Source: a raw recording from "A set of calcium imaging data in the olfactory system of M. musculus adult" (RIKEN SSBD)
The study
In vivo two-photon GCaMP imaging at several stages of the adult mouse olfactory system, comparing activity during nasal airflow with activity during odors at several dilutions.

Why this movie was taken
It is one trial of a concentration series (amyl acetate and ethyl hexanoate at several dilutions, plus blanks) in a tracheotomized mouse given artificial sniffs, one per 0.6 s (inferred). The label reads as ethyl hexanoate 1:8100. The signal is GCaMP3 (brighter when calcium rises) in olfactory bulb mitral/tufted cells, inferred to be dendrites in glomeruli. Both panels show the same 501 x 24 µm strip, 0.66 µm per displayed pixel. Top: gray fluorescence, fixed contrast, lightly smoothed. Bottom: dF/F against the mean of 48-53 s, blurred 4 µm: black no change, red +30%, yellow +80%, white +150% or more, blue -25%, cyan -50%. 198 frames, 0.111 s apart, each the mean of 3 scans, cover 48.0-69.8 s of a 73 s recording. No stimulus or breathing trace exists; odor onset near 55 s is inferred from other trials, and its end is not given. Motion and bleaching are uncorrected; detector offset is not subtracted.

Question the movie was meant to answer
Does fluorescence in this strip change during the trial, and if so where, when and in which direction?

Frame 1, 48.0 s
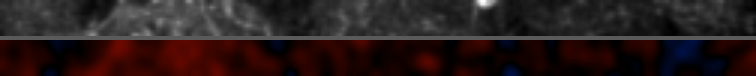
Mitral and tufted cells, the olfactory bulb's output neurons, each send an apical dendrite into a glomerulus, where the dendritic tuft receives glutamate from sensory axons that express one receptor type. Local periglomerular and short-axon cells regulate that input by inhibition. Calcium enters the tufts during synaptic drive and spiking, so GCaMP3 reports their activity, smoothed over a few hundred milliseconds.

Tracheotomy separates breathing from nasal airflow, so each artificial sniff delivers a controlled pulse to the epithelium. Airflow alone can drive some glomeruli, since sensory neurons are known to respond to pressure changes in the nose (reviewed in PMC8007577). The trial asks what dilute ethyl hexanoate adds to that background, or takes from it.

The tissue is now in its pre-odor state, about 7 s before the inferred onset. The brightest neuropil, a fibrous patch roughly 120 µm across, is probably one large glomerulus or two neighbours, and the darker gaps probably separate glomeruli. This patch sits about 10% above its own baseline mean, while the other neuropil lies within a few percent of baseline. Its tufts may be caught near the peak of a sniff-driven calcium transient, but spontaneous activity, early bleaching or movement could also explain one frame. The very bright compact spot is possibly a cell body.

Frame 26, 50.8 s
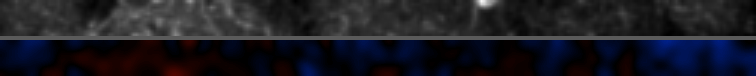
Before the inferred odor onset, the tufts already beat with the airflow, one calcium cycle per 0.6 s sniff. GCaMP3 in the large fibrous patch swings between about +10% and -10 to -12% on every sniff, with highs at 48.4-48.5, 49.1, 49.7 and 50.3 s, and much of the neighbouring neuropil rises and falls with it at about half that size. A probable glomerulus at the far end of the strip keeps the same period but runs about 0.2 s, a third of a cycle, behind: it is high at 48.7-48.8, 49.3 and 50.4 s and low at 48.4 and 50.8 s.

The repeated recovery argues against bleaching as the cause of the early high signal, and the lag argues against a uniform brightness change. Airflow therefore probably drives these glomeruli at different phases; a blank trial of this series shows the same rhythm and the same lag at the far end. In other work, glutamate input itself reaches different glomeruli with different latencies and durations (PMC8059884), and inhibition or tufted-mitral differences could add to that. The tissue moves sideways by only about 0.1 µm or less with each sniff, which leaves movement in depth as the remaining artefact.

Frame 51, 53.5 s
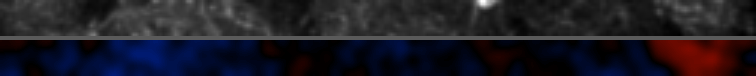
The glomeruli keep beating with the airflow without drifting, since the inferred odor onset is still about 1.5 s away. Tuft GCaMP3 in the large fibrous glomerulus reaches about +10% at 51.5, 52.1, 52.7 and 53.3 s and falls to about -12% at 51.2, 51.9, 52.4 and 53.1 s, one cycle per 0.6 s sniff. The neighbouring neuropil follows with about half the swing and peaks some 0.05 s later.

The far glomerulus again runs about 0.2 s behind, and its response varies between sniffs: it reaches only about +3 to +6% on the beats from 51.1 to 52.9 s, then +12% at 53.4-53.5 s within a fairly sharp border while the large patch is already falling. Delayed sensory input or later release from inhibition could explain the lag, and variable receptor drive the changing size. In a blank trial of this series the large glomerulus beats just as strongly while its neighbour hardly beats, so tissue movement shared by the whole strip is an unlikely source, although movement in depth cannot be excluded.

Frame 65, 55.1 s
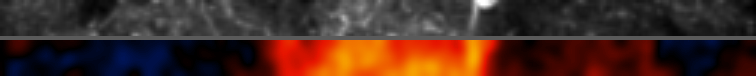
Odor input has probably arrived: one glomerulus next to the large fibrous one switches on abruptly. Its tufts are about 5% below baseline at 54.9 s, about 20% above it one sample later at 55.0 s, and about 50% above it at 55.1 s, across roughly 150 µm with steep borders. Until now this neuropil had largely followed the large patch, so it emerges as a separate unit, probably served by an ethyl hexanoate-sensitive receptor. Synchronous glutamate release from its sensory axons could depolarize many tufts together. The thin process running to the bright compact spot brightens with the very first step, which suggests a tufted cell with its dendrite in this glomerulus.

The large glomerulus only continues its fluctuation, high at 54.5 s, low at 54.9 s and near baseline at 55.1 s. The far one beats more weakly than at 53.5 s, reaching about +5% at 54.6-54.8 s, so its response does vary between sniffs. Fine structures brighten in place while neighbours change little, which argues against a focus shift. A blank trial of this series shows no rise in this glomerulus at this time. Later sniffs must show whether the response repeats.

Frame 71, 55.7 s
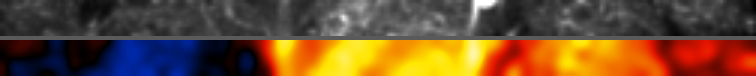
The odor response repeats on a second sniff and spreads to more glomeruli. The responsive glomerulus reaches about 65-70% above baseline by 55.2-55.3 s, sags to about 55% at 55.4 s, then climbs to roughly 75% by 55.6-55.7 s. The roughly 0.5-0.6 s between rises suits one pulse of receptor input per sniff. GCaMP3 has barely decayed in between, so calcium probably summates, with slow indicator decay contributing. The process at the bright cell body follows the same two steps, and another thin process is bright at the opposite border.

Neuropil beyond that cell body joins in: its main territory gains about 20-25% at 55.2 s, partly relaxes, then reaches about 55-60% by 55.7 s. The far glomerulus follows weakly, gaining about 10% on the first sniff and about 20% on the second. This growth could reflect rising odor concentration or recurrent excitation.

The large fibrous glomerulus instead falls to about 15% below baseline at 55.4 s and recovers only to about -6% at 55.6 s, missing its usual sniff peak of about +10%. Lateral inhibition from active neighbours is plausible, though so is weaker receptor drive. In a blank trial of this series it does not fall, so the loss belongs to the odor. Its fibres stay in place, making a sideways shift an unlikely cause.

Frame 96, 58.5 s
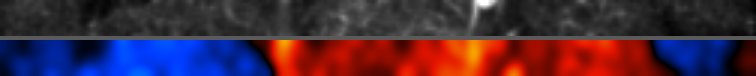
The odor response is fading in the excited glomeruli while suppression grows beside them, with the sniff rhythm running through both. The main responsive glomerulus pulses on every sniff, with successive peaks of about 75, 70, 55, 50, 42% and troughs falling from about 45 to 22%, the last at 58.5 s. Since both peaks and troughs fall, the decline exceeds sniff ripple. Receptor adaptation, presynaptic inhibition of sensory axons or falling odor could explain it. The territory beyond the cell body declines more slowly, with peaks of about 60% at 56.4 s and 45% at 58.2 s. The two thin processes stay brighter than the surrounding tufts, perhaps because those cells adapt less.

The large fibrous glomerulus sinks to beats between about -14 and -24%, roughly half their pre-odor swing. In a blank trial of this series it rises slightly instead, so its suppression is odor-evoked. The smaller swing suits lost airflow drive as well as lateral inhibition; in other work, suppressed mitral/tufted calcium nearly always came with reduced glutamate input (PMC8059884). The far glomerulus loses its rise by about 56.6-57 s and swings between about -4 and -11% by 58.5 s. It dims at least as much in the blank at the same time, so this part may reflect a change in airflow rather than odor. Bleaching alone would not spare the excited territories between them.

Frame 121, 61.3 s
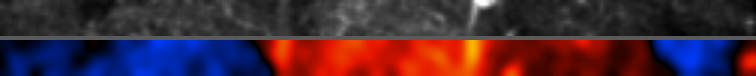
The odor response has settled into a weaker, sniff-modulated state, and the two excited territories now separate. The main responsive glomerulus beats on every sniff: its peaks level off at about 40, 35, 32, 33 and 37%, the last at 61.2 s, while its troughs ease from about 17 to 12%. Its tufts therefore still receive pulsed input, with a slight gain on the last sniff. The territory beyond the cell body surges to about 55% at 59.4 s, reaches only about 40% and then 35% on the next two sniffs, and falls to about 12-15% by 61.2-61.3 s as its neighbour rises. It is probably a separate glomerulus with different sniff-to-sniff gain.

The far glomerulus briefly escapes suppression on the same 59.4 s sniff, reaching about +5%, then returns to about -15%. The large fibrous one stays about 10-25% below baseline throughout, its beat still about half the pre-odor size and in phase with the main glomerulus. That suggests sustained inhibition, or weakened drive, with residual sniff input on top, rather than inhibition mirroring each neighbouring burst. Opposite changes in adjacent territories argue against bleaching or a uniform focus shift.

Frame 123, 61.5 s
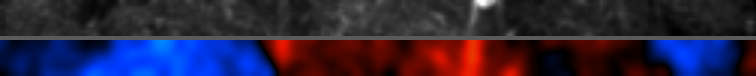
The tufts drop into an ordinary trough between sniffs. The main responsive glomerulus goes from about 32% above baseline to roughly 12% in 0.2 s, matching its troughs at 60.3 and 60.9 s in both depth and timing, so by itself this fall does not mark a further decline. The process at the cell body falls to about 35%, also near its last trough, and again outlasts the surrounding tufts; the process at the opposite border falls to about 20%, its lowest since odor onset.

The territory beyond the cell body sinks to near baseline, below all its earlier troughs, so its response is ending first, perhaps from adaptation or lost receptor drive. The large fibrous glomerulus returns to about -24%, the floor it has touched on recent sniffs, and the far one stays near -17%.

The main and large glomeruli fall together because their sniff phases nearly coincide, so a separate wave of inhibition is not needed to explain it.

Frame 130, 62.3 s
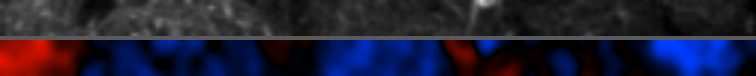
The odor drive is probably ending, because the main responsive glomerulus no longer recovers with the sniff. Its tufts sink through baseline at about 61.8 s and drift to about 10% below it by 62.3 s, with no rebound at the expected phase near 61.7 s. Odor removal, lingering inhibition or adapted sensory axons could each produce such an undershoot.

Airflow input evidently continues. The territory across the dark gap from the large fibrous glomerulus was itself held about 10% below baseline during the odor and flips within a single sniff, from -9% at 61.5 s to +16% at 61.7 s; it relaxes by 62.1 s and reaches about +18% at 62.3 s, one sniff later. So fast a release suits the return of sensory drive or the end of active inhibition. The large glomerulus eases only from -24 to -16% on the first beat, then recovers from about -26% to -6% on the second. The far glomerulus stays near -18%, so release is not general.

Paired gains and losses beside the cell body fit a slow sideways drift of about 0.5 µm in the tissue.

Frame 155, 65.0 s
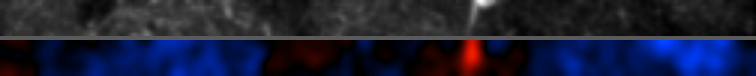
The glomeruli nearest the former odor response return to a beat on every sniff, probably driven by airflow. The large fibrous glomerulus peaks at about +4% at 62.9 s, its first rise above baseline since odor onset, then at +8, +9 and +11% on the next three sniffs, with troughs of about -10 to -16%; this is its pre-odor swing. The main responsive glomerulus climbs out of its undershoot more slowly, from about -13% at 62.7 s, with peaks of -1, +5, +11 and +13%. The territory across the dark gap reaches about +15% on each beat. By 65.0 s the large one is near -10% and the main one near baseline. The undershoot and suppression were therefore reversible, as expected if odor input is gone and inhibition, or a loss of drive, is wearing off.

Recovery is uneven: the far glomerulus stays near -18% with almost no beat, and tissue beyond the cell body slips to about -5 to -9%. Lasting inhibition or lost drive could hold them down; bleaching is less likely, since a blank trial of this series shows no such loss at this time. The thin process at the cell body climbs with the main glomerulus, peaking at about 20, 30, 35 and 37%, so its cell may be active again.

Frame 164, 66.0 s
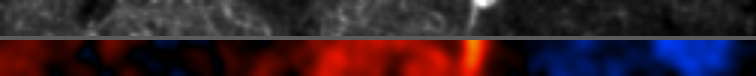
The tufts keep a clear airflow rhythm, with two full beats 0.6 s apart and a consistent order between glomeruli. The large fibrous glomerulus leads, at about +10% at 65.3 s and already easing at 65.4 s as the main odor-responsive one reaches about +20%. Both return to their trough by 65.7 s, then repeat: together high at 65.9 s, but at 66.0 s only the main one stays up, near +20%. The lag could reflect later sensory input or slower inhibitory truncation in the main glomerulus. Its beats top its 64.8 s peak of about +13%, perhaps from waning inhibition or residual odor. The process at the cell body follows, its brightest part reaching about +55%.

The far glomerulus stays near -15 to -18%, with almost no beat, so its airflow drive is probably still lost or suppressed. Tissue beyond the cell body sits about 6% below baseline with almost no beat either.

A uniform focus shift would not explain the lag, and sideways movement at the sniff rate is too small to explain the beats, though movement in depth could add to them.

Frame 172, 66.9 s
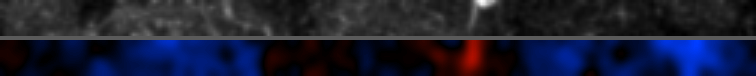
The airflow rhythm completes another beat with the same order between glomeruli, so the lag is probably a stable property of these circuits rather than chance. The large fibrous glomerulus drops to about -13% at 66.3 s, rises to about +9% at 66.5 s, and is already easing at 66.6 s as the main odor-responsive one peaks near +22%. By 66.9 s they are near -10% and baseline. The main glomerulus's peak matches the previous one, so its beats are no longer growing, as expected if sniff drive and inhibition have reached a steady balance.

The process at the cell body keeps time but swings between about +20% and +45%, probably on raised resting calcium. The territory beyond that cell stays about 5-8% below baseline with little beat, and the far glomerulus behaves the same way at a lower level, so recovery favours the other side. Lasting inhibition or lost drive could explain this.

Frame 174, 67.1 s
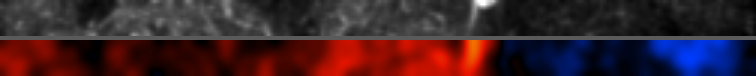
The next airflow beat arrives on schedule, about 0.6 s after the last, and now the rising phase is caught. Tufts of the large fibrous glomerulus jump from about -10% to +6% by 67.0 s and then level off. The main odor-responsive glomerulus gains about 10% by then and keeps climbing to about +22% at 67.1 s. That is what a beat running slightly later in the main glomerulus would look like when sampled every 0.11 s; a longer rise, from more prolonged sensory input or later inhibition, could also produce it. Its peak is about the same as on the last two beats, consistent with a steady rhythm.

The process at the cell body climbs in parallel to about +50%, and the territory across the dark gap also joins, near +13%. Beyond the cell body, tissue eases only slightly toward baseline, and the far glomerulus stays near -18%, still without a clear beat. A sniff-locked shift in depth could add to the abrupt first jump, but less easily explains the main glomerulus's continued climb while its neighbour holds level.

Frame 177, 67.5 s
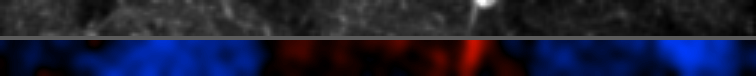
The tufts now relax between airflow pulses, the large fibrous glomerulus ahead of the main odor-responsive one. The large one goes from about +6% to just below baseline by 67.3 s and about -14% by 67.5 s. The main one still holds near +19% at 67.3 s and falls only afterwards, to about +3%. The territory across the dark gap falls almost together with the large one, from about +13% to +8% and then -3%; it looks raised longer mainly because its whole beat rides on a higher level.

The large glomerulus's input therefore probably ends slightly sooner than that of the main one, or inhibition, perhaps from its still active neighbour, cuts it short. Its trough resembles its pre-odor lows, and the baseline averages whole sniffs, so this dip need not mean lingering odor suppression.

The process at the cell body declines with the main glomerulus from a higher level, from about +50% to +30% in its brightest part. The far glomerulus stays near -16%, still without a clear beat. The staggered falls argue against a uniform focus shift.

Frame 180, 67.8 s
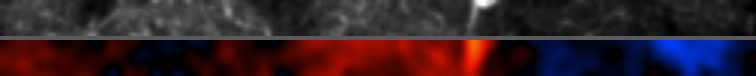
The next airflow beat arrives on time, again about 0.6 s after the last, with the main odor-responsive glomerulus once more behind. Tufts of the large fibrous glomerulus recover from about -14% to baseline by 67.6 s, while the main one barely moves from +3-4%. It then climbs to about +13% at 67.7 s and +16% at 67.8 s, as the large one peaks at about +6% and slips back. Here the lag is visible at the start of the beat, which suits a later arrival of input or calcium in the main glomerulus, although calcium still decaying from the previous beat could hide an early start.

The large glomerulus peaks at about the same height as on the last beat. The territory across the dark gap reaches about +12%, and the process at the cell body about +50%. The far glomerulus stays near -15 to -18%. The unequal first step argues against a uniform focus shift.

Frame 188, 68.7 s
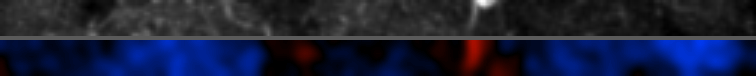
The tufts pass through one more full airflow beat and end in its trough, with recovery still confined to one side of the cell body. After troughs near 68.0-68.1 s, the large fibrous glomerulus rises from about -14% to +6% by 68.3 s and levels off, while the main odor-responsive one reaches about +9% with it and then +14% at 68.4 s. By 68.6 s the large one is back near -11%, but the main one is still slightly raised. The delay therefore shows at the end of this beat as well as at the start of the last one. A whole beat shifted by less than one 0.11 s sample would alternate in this way, so a change in mechanism between beats is not needed.

The main glomerulus's last peaks are slightly lower, about 22, 16 and 14%, with little change in its troughs; weaker drive is possible, but the sampling moment also shifts from beat to beat.

The process at the cell body swings between about +20% and +45-50%. The far glomerulus stays near -17%, without a clear beat, so a uniform brightness change is unlikely.

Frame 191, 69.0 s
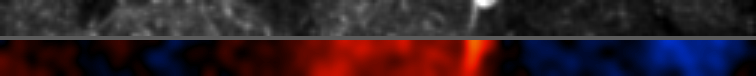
The next airflow beat arrives about 0.6 s after the last, and the main odor-responsive glomerulus peaks slightly higher again. Its tufts start from about baseline or slightly below, gain only about 5% by 68.8 s, then reach about +18% at 68.9-69.0 s, so any decline over the last beats was not progressive, and beat-to-beat variation or sampling moment is more likely than adaptation or bleaching.

Tufts of the large fibrous glomerulus make the bigger first step, from about -13% to just above baseline. They reach about +8% at 68.9 s and are falling back by 69.0 s while the main one stays high, again with the whole beat slightly later in the main glomerulus.

The process at the cell body rises to nearly +50% in its brightest part. The far glomerulus eases from about -17% to -12% at 69.0 s, which could be a weak, late airflow beat or the start of recovery; one sample cannot tell these apart.

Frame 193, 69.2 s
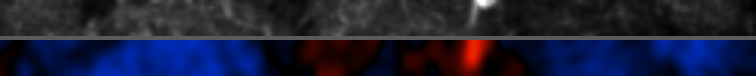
The tufts relax between airflow pulses again, with the large fibrous glomerulus leading. Its GCaMP3 goes from near baseline to about -8% by 69.1 s and -14% by 69.2 s. The main odor-responsive glomerulus falls alongside but from a higher level, from about +18% to +9% and then +3%, so its beat ends later. Only patches of it stay raised, perhaps tufts of different cells clearing calcium unevenly.

The territory across the dark gap drops to about -1% by 69.1 s and -5% by 69.2 s, nearly in step with the large glomerulus, as on other beats.

The process at the cell body is the slowest, easing only after 69.1 s. The far glomerulus holds near -12%, slightly less suppressed than before, without falling back as its neighbours do. That suits a slow easing of its suppression better than a passing beat.

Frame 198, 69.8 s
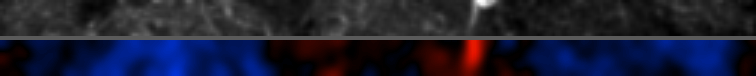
The tufts complete one last airflow beat, trough to trough in about 0.6 s. Those of the large fibrous glomerulus recover from about -14% to just below baseline by 69.4 s, while the main odor-responsive one sinks slightly to about baseline. The large one peaks near +9% at 69.5 s and is falling as the main one reaches about +14% at 69.6 s; they end near -12% and slightly above baseline. The main glomerulus again runs slightly later through the whole beat, which a small delay in sensory input would explain more simply than separate effects on onset and ending.

The process at the cell body peaks near +45-50% with the main glomerulus, consistent with its dendrite belonging there. The far glomerulus begins to recover: having stayed near -17% for several seconds, it reaches about -10% over the last three samples, in all parts of its area. Its odor-related loss is therefore starting to reverse, which argues against bleaching, although a slow change of focus could contribute.

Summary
Mitral and tufted cells extend dendritic tufts into glomeruli, where sensory axons excite them and local interneurons regulate that input. GCaMP3 reports the resulting calcium. From 48.0 to 54.9 s the tufts beat on every 0.6 s sniff, by about ±11% in the large fibrous glomerulus and ±5% in the main one, with the far glomerulus about 0.2 s behind; airflow is the probable drive. At 55.0-55.1 s, near the inferred odor onset, the main responsive glomerulus switched on, reaching about 75% above baseline by 55.7 s. Territory beyond the bright cell body joined it, to about 60%. The large glomerulus meanwhile sank to about -14 to -24% and lost half its beat, and the territory across the dark gap fell by about 10%.

Excitation weakened over successive sniffs, with peaks near 35% by 61.2 s, then gave way to an undershoot of about 10% by 62.3 s. The territory across the gap rebounded within one sniff at 61.7 s, and the large glomerulus regained its full beat from about 63 s. The main one followed, with a beat larger than before the odor (about 18 against 11 percentage points) on a slightly raised mean. The far glomerulus stayed near -17%, almost without a beat, until it began to recover at 69.0-69.8 s.

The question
Yes, fluorescence changes, in both directions and by place. It rises in the main responsive glomerulus and beyond the cell body from 55.0-55.7 s, and briefly in the far glomerulus (about +20% at 55.7 s). It falls in the large glomerulus from 55.4 s and in the far one from about 57 s.

A blank trial of the same field shows which changes need odor. There the main glomerulus stays flat and the large one rises slightly between about 55.5 and 61.5 s, so the excitation and the large glomerulus's suppression are odor-evoked. The far glomerulus dims by about 12-15% in the blank over the same window, so its fall during the odor may be due to a change in airflow. In the blank it recovers promptly at about 61.8 s, so its low level afterwards in this trial is probably an odor aftereffect.

The movie answers where, when and in which direction clearly, but the cause only partly. Odor timing is inferred and there is no breathing trace. Sideways movement at the sniff rate is about 0.1 µm or less, with a slow drift of about 0.5 µm around 58-63 s; movement in depth is not measured. One trial and one blank cannot establish reliability or concentration dependence.

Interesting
1. Suppression differs between glomeruli: the large one and the territory across the gap release within one to three sniffs after the odor, while the far one stays low for about 7 s. This could reflect different inhibitory circuits or different receptor drive. In other work suppressed mitral/tufted calcium nearly always came with reduced glutamate input (PMC8059884), so lateral inhibition should not be assumed. I am fairly sure of the difference, less of its cause. Image sensory axon release with a glutamate sensor, and silence short-axon or periglomerular cells.

2. The main glomerulus beats later than the large one, by about 0.04 s before the odor and 0.07 s after it, through both rise and fall. A later arrival of input, or calcium still clearing after the odor, may set this. I am moderately sure, because the lag comes from many sniffs sampled every 0.11 s. Image faster with a sniff trace.

3. The main glomerulus and the process at the cell body stay raised after the odor, the process by about 30% on average, with nothing comparable in the blank. Lingering odor in the mucus, a sensitized airflow response or persistent firing could do this. In trials of this series with stronger ethyl hexanoate and with amyl acetate, the main glomerulus also rises again late, which supports a real aftereffect. I am fairly sure it exists, unsure of its source. Record for longer after the odor and record from the cell.

